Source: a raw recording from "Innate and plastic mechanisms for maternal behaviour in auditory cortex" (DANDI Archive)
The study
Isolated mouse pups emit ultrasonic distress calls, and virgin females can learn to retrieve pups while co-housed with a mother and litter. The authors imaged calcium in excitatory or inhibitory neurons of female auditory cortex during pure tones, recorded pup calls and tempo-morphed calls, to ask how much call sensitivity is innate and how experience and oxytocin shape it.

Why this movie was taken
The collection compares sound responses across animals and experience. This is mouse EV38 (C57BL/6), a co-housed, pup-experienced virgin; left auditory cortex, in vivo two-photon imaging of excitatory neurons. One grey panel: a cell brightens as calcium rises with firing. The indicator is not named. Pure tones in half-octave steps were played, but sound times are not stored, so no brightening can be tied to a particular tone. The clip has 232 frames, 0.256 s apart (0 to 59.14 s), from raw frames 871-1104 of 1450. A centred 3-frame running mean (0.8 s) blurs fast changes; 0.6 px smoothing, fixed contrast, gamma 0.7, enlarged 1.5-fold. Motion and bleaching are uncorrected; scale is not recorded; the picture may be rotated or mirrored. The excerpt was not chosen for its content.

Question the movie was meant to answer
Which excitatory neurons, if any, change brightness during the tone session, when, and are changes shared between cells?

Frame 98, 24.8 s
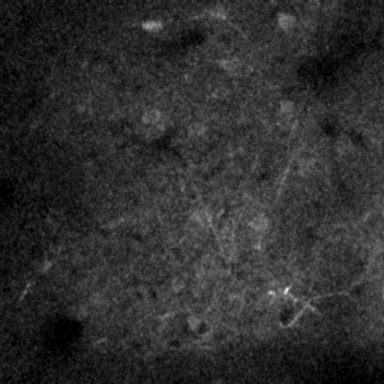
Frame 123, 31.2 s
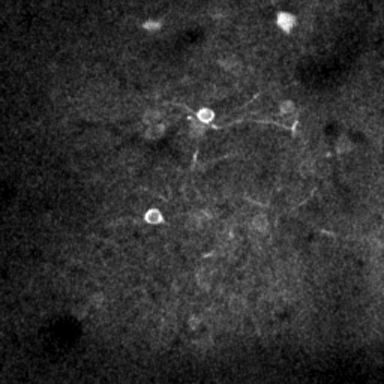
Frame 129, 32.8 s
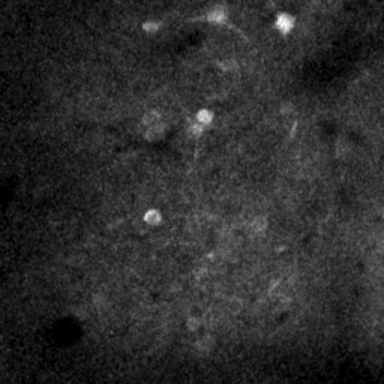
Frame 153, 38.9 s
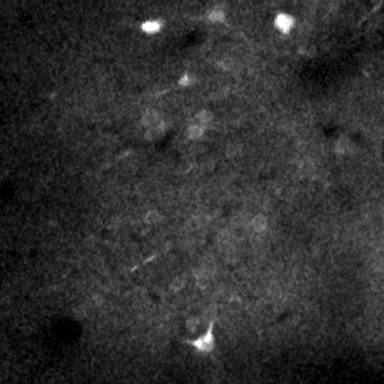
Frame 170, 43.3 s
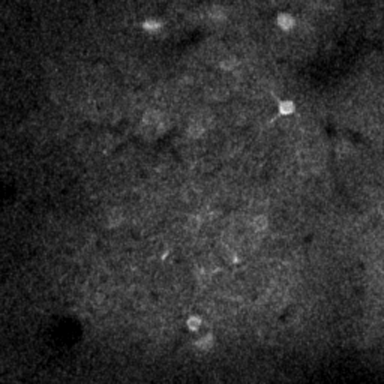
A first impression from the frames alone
The same neuron appears to light different dendritic branches in two bursts about 3.6 s apart. Seen: at 31.2 and 32.0 s the long arching dendrite running toward the angular cell is bright along its length. At 35.3 s, soon after the next somatic peak, that dendrite is only faint, while a straight process leaving the same side of the soma and running obliquely toward the top edge is clear. At 32.0 s, also shortly after a peak, the balance is the opposite. Established: back-propagation and local dendritic spikes can differ between branches. Inference: branch-selective calcium entry, perhaps from different inputs driving each burst. The notes treat the dendrites as one unit. A small depth change, a different neuron owning the oblique process, or a weaker second burst could also explain it.

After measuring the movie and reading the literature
Apparent dendrite switching may be tissue movement
One auditory cortex neuron seems to light different branches in two bursts, but both branches light in both bursts, and the change in balance coincides with a small tissue movement that may have shifted which parts were in focus.

Depth, branch ownership and unsmoothed data could not be tested here, so what follows separates a visible change from an inferred cause, in one neuron.

If a cortical neuron lit one dendrite in one burst and another dendrite 3.6 s later, its branches would be handling calcium separately. The upper cell of the touching pair seems to do so at 31-32 s and 35 s. The change in balance is real: the arch dominates first, then the straight oblique process near the soma, and a search for misplaced lines does not remove it. But both branches light in 2 of 2 bursts. The oblique's outer part was more than twice as bright in burst 1, on the same path within about 2 px, and the arch stays 3.5 SD above baseline in burst 2. The picture is one of different stretches, not of exclusive branches.

The tissue moved by about 1 px during burst 2. In 2 of 2 movement episodes during bright bursts the arch is low: it also falls to near zero within burst 1 when the frame moves, while the vertical dendrite stays lit, and it does not do so in the unmoved burst near 46 s. The relation of the arch to displacement exceeds circular shifts (p 0.019), but it rests on three bursts. Across both movies of this field, the 5 events with visible branches sort by displacement as expected, a split chance gives 1 time in 10.

Several measurements go against this. The oblique itself does not follow displacement significantly, and its rise within burst 1 is marginal. The bursts at 31 and 46 s differ at similar displacement. In the second movie the relation has the opposite sign, and the arch is visible at negative displacement. Background texture follows displacement only moderately and drifts. Most somatic peaks, 14 or more of 19, show neither branch clearly, so visibility depends on more than this shift.

Processing cannot be ignored. The 0.8 s mean blends positions, clipping hides the soma's size in burst 1, no motion was corrected, a single plane misses dendrite above and below, and the excerpt contains three usable bursts. Averaging alone would not create a branch; an uncorrected change of plane could create the switch.

I judge a movement-linked change of plane, helped by a weaker burst, most likely (70%), with true branch selectivity at 12%. The nearest paper opened, PMC7318612, already describes small structures changing brightness with axial motion, and PMC6821494 finds L2/3 dendritic events nearly always global. The source paper could not be opened; its record mentions no dendrites. Nothing is left as new without matched-depth data.

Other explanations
1. True branch-selective calcium entry or local dendritic spikes (about 12% as main cause). For: the fall of the arch survives line search; the second movie does not repeat the displacement relation; 31 and 46 s differ at similar displacement. Against: both branches light in 2 of 2 bursts; arch loss also happens within burst 1 when the frame moves.
2. Oblique belongs to the touching lower cell or another cell (about 13%). For: the lower cell brightens from f134; the process leaves near the contact. Against: the one solo event of the lower cell (rec_15980570, f225-228) shows neither branch, and the distal oblique lights in burst 1 when that cell barely changes. Not excluded: most upper-cell peaks show neither branch either, including its largest in that movie (f181).
3. Weaker second burst only (about 5%). For: upper soma 0.72 against at least 0.957 (clipped), vertical 0.257 against 0.319. Against: it predicts no brighter proximal oblique.
4. Photon noise or repeated frames: rejected; signals reach 6.4 SD (oblique, burst 2) and 13.2 SD (arch, burst 1), no repeated frames.

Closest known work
Nearest: PMC7318612 (opened at passages): axial brain motion makes structures change intensity; somata, about 10 um, change little, boutons much. Same: single-plane two-photon imaging in mouse cortex. Differs: boutons in visual cortex, with depth measured from vessels. Nothing new is left if the movement explanation holds; only a possible branch difference at matched depth would be, and as one case of a known kind.
PMC6821494 (opened at passages): in L2/3 motor cortex nearly all dendritic transients coincide with global events, though branch amplitude may be modulated. Same: soma and dendrites of pyramidal cells. Differs: traced, motion-corrected dendrites.
PMC6974354 (opened at passages): L5 V1 tuft, on average 3% branch-specific transients, mostly the smallest. Differs: layer, compartment, area.
PMC9233502 (opened at passages): auditory cortex L2/3 tuft events occasionally localised to one branch. Same area; differs: tuft, anaesthetised, z-stacks.
PMC8387235 (opened at passages): a later maternal-behaviour study that cites the source work; the passages seen contain no dendrite result.

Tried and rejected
A first depth index failed its own control (held-out states -0.37 and -0.26 instead of either side of zero) and was replaced by texture regression, which is only moderate and drifts. Branch-to-soma ratios dropped because the soma clips. Lower-cell ownership tested with its one solo event, not supported but not excluded. My earlier claim that the oblique clearly rises inside burst 1 is withdrawn as marginal. Line search shows misregistration alone does not explain the arch. Absolute depth was not compared between movies: the second is offset by about 7-8 px.

